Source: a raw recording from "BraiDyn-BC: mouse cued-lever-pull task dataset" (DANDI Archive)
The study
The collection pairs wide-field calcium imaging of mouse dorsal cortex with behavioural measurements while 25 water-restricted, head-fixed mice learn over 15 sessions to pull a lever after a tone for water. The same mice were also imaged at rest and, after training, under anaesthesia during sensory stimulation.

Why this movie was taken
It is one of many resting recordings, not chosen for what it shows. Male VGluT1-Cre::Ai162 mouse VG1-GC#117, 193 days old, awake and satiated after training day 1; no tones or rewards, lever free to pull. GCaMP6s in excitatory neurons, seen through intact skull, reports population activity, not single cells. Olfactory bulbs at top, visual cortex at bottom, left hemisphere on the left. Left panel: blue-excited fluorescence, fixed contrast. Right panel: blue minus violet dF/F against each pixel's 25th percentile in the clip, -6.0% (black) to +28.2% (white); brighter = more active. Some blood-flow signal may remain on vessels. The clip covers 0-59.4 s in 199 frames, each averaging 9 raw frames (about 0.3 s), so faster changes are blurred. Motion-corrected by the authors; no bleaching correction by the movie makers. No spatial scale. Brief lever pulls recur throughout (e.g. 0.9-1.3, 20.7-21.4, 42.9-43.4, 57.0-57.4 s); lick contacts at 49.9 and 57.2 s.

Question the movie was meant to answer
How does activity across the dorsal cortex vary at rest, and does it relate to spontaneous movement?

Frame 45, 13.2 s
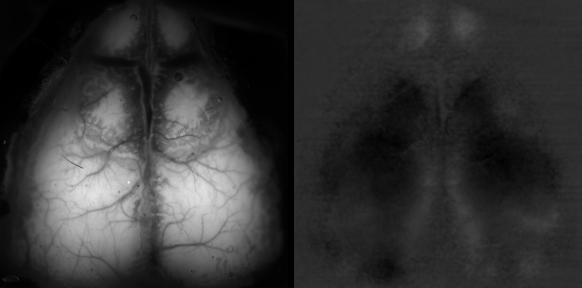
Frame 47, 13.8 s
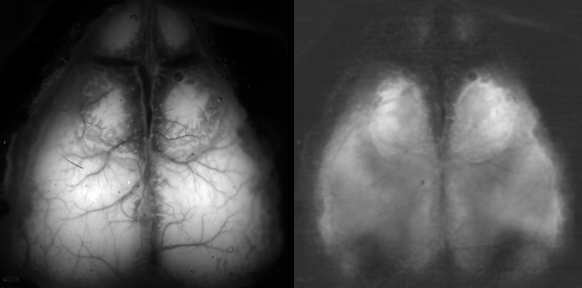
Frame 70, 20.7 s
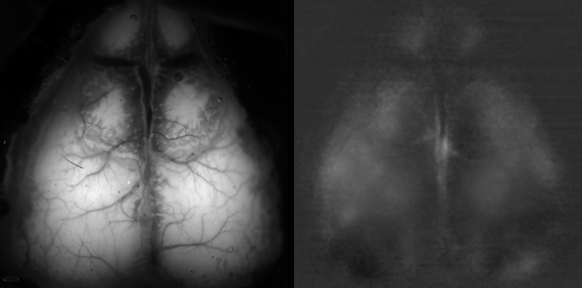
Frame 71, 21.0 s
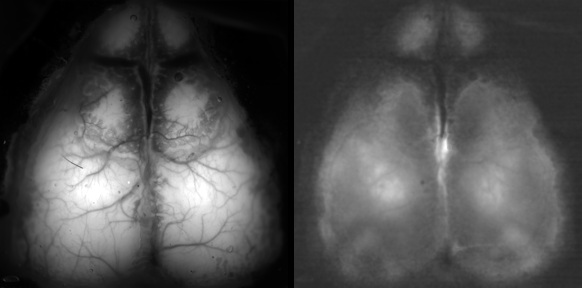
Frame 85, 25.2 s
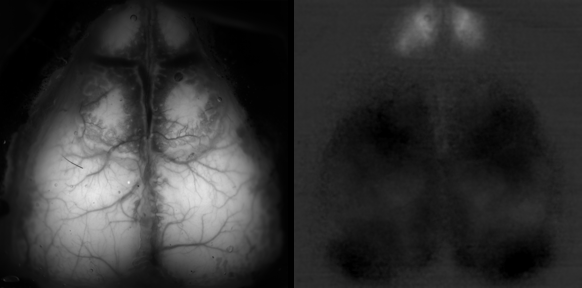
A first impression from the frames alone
Recurrent one-frame frontolateral bursts with changing dominant side and a fixed posterior border. Frames: excitatory populations in frontal-motor and lateral cortex jump from baseline or deep suppression to about 20% within one 0.3 s frame (12.3, 13.8, 35.4 and 52.2 s). The stronger side is right at 12.3 s and left at 52.2 s. The burst at 52.2 s stops at an oblique border in front of visual cortex, which stays near or below baseline, and the border is still in place at 52.5 s as the burst weakens, so no spread across it is resolved. Deep frontal suppression follows by 53.7-54.3 s. Known: some GCaMP6 lines show abnormal synchronous events that favour this territory (PMC5604087). Inference: a bistable frontal-lateral network is recruited by face or forelimb commands, by rebound, or by abnormal synchrony. The switch of side argues against one fixed focus. The 13.8 and 35.4 s bursts fall in or just before a pull frame, but the 12.3 and 52.2 s bursts have no recorded pull.

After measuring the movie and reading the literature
Sudden frontolateral cortical bursts in a resting mouse
Four times in one minute, nerve cells across the front and sides of a resting mouse's cortex lit up together within a third of a second, three of those times fading almost as fast and leaving the visual area at the back mostly dark; what triggers them is not known.

The cause of these bursts could not be tested: that needs face video, raw 30 Hz frames and field potentials. What can be seen is this. In a resting mouse, excitatory neurons of the frontal, motor and lateral cortex discharge together four times in a minute. The frontal signal climbs 15-21 points within one 0.3 s frame; the next largest rise is 9. Three of four lose half their height in about 0.6 s; the fourth, at 35.4 s, merges with a lever movement. The rise is in the uncorrected fluorescence, the image does not move, and the olfactory bulb does not brighten.

The first reader's description holds with limits. The onset maps are alike (0.73-0.90). Three of four spare visual cortex, and their lateral edge falls within eight rows in 11 of 12 measurements, but medially it wanders. The fourth spreads backwards over the next second, and a burst at 7.5 s fills visual cortex. Left dominance at 52.2 s is clear; the opposite dominance at 12.3 s is slight. Two start from suppression and three end in a modest trough.

Fast frontal bursts occur in all five other movies, but only 8 of 19 bursts overall spare visual cortex; in mice #54 and #122, 9 of 11 do not. Recent visual activity does not predict sparing.

The same mouse at work shows matching maps (0.70-0.91) at four sudden rises, each at a lever pull, and the one at 40.2 s on day 2 also leaves visual cortex dark. So the territory is not peculiar to rest. I infer small, often unlogged movements as the best single explanation, at about 38%. Much speaks against it: only two of four resting bursts are near a pull, which chance gives one time in five; most pulls bring no burst; none of 12 bursts in the three other resting mice is at a pull; and several movement onsets have different maps (record).

Interictal-like synchrony, known from some GCaMP6 lines (PMC5604087), is close behind. It fits amplitude, brevity and territory, and in #54 also rate. Against it stand the source paper's statement that its animals show no such activity, resting on a figure I could not see, and surrogates that do not show more sharp peaks than expected. A normal burst of quiet wakefulness is equally hard to exclude. Bistability and rebound are not supported.

Averaging nine raw frames cannot make these bursts but hides their true speed, side lag and spread. The kind of event is known; what remains new is its presence at rest in the four mice of this line that I opened.

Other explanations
Line-related abnormal (interictal-like) synchrony, about 30%. For: >10% amplitude, brevity, anterolateral territory, sparing of visual cortex and near-bilateral symmetry as in PMC5604087; width gap in this clip; #54 has 9 bursts per minute (0.15 Hz), inside the 0.1-0.5 Hz of that paper, and none of those nine is at a pull. Against: this clip has 4 per minute (0.07 Hz), below it; source paper reports none in its animals; matching maps at pulls in task; 11 of 19 bursts over the movies do not spare visual cortex; sharp-peak count not above surrogate. Not tested: electrical recording, non-GCaMP control.

Physiological synchronous burst of quiet wakefulness or drowsiness, about 28%. For: four of five bursts, counting 7.5 s, fall in 2-s bins of body load 0.2-0.5; field-wide sharp peaks number 4 at rest but 0 and 1 in the two task movies of the same mouse. Against: day and behaviour differ between those movies; resting mouse #85 has 0 field-wide sharp peaks; no pupil or electrical data.

Refractory visual cortex: not supported, rho 0.26 (p=0.28) and 0.08 (p=0.76), 19 bursts pooled over four mice. Bistable network with rebound: not supported, 2 of 4 start above baseline. Optical, motion or subtraction artefact: about 3%.

Averaging and excerpting: averaging nine raw frames cannot create a 15-20 point regional rise that is also in the blue panel, but it hides rise time, left-right lag and any spread within 0.3 s, so 'one-frame' onset and 'no spread' are limits of sampling. 'Below baseline' is relative to this clip's 25th percentile. Scattered light through the skull blurs the border. One 60 s excerpt of a 10 min session cannot give the amplitude distribution.

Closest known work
PMC5604087 (opened), nearest: brief, >10% widefield 'flashes' with interictal-like field potentials, largest in anterolateral cortex, often absent from visual cortex, nearly always bilateral. Same: amplitude, territory, brevity, visual sparing in 3 of 4 bursts here. Differs: mostly Emx1-Cre/Ai93 (GCaMP6f); Slc17a7-Cre;Camk2a-tTA;Ai93 1/5, Slc17a7-Cre;Ai95 0/7, Ai162 not in its table; confirmed electrically; here matching maps also occur at pulls, and two other mice mostly include visual cortex. Left as new: only that fast large bursts are visible in this line at rest (4 of 4 mice opened), cause unknown.
PMC12307678 (opened in passages): same animals, reports no such signs.
PMC6086366 (Daigle 2018; not in the open collection): not read.
PMC5550430 (abstract only): drug-induced interictal events in V1.
PMC13326863 (abstract only): whisking with subtle body twitches and auditory cortex; a lead for unlogged small movements.

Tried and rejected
Refractory visual cortex as cause of the border: no correlation. Fixed border as a general property: only 8 of 19 bursts spare visual cortex. Lamp flash, image motion, duplicated frames: excluded. Separate event class by surrogate test: only jump size, not count, is exceptional. Deep suppression as an obligatory precursor or sequel: 2 of 4 and 3 of 4. Lever locking at rest: 2 of 4, near chance. Not runnable here: raw 30 Hz frames, face video, electrophysiology. Literature: 10 searches found no report of these events in Ai162.

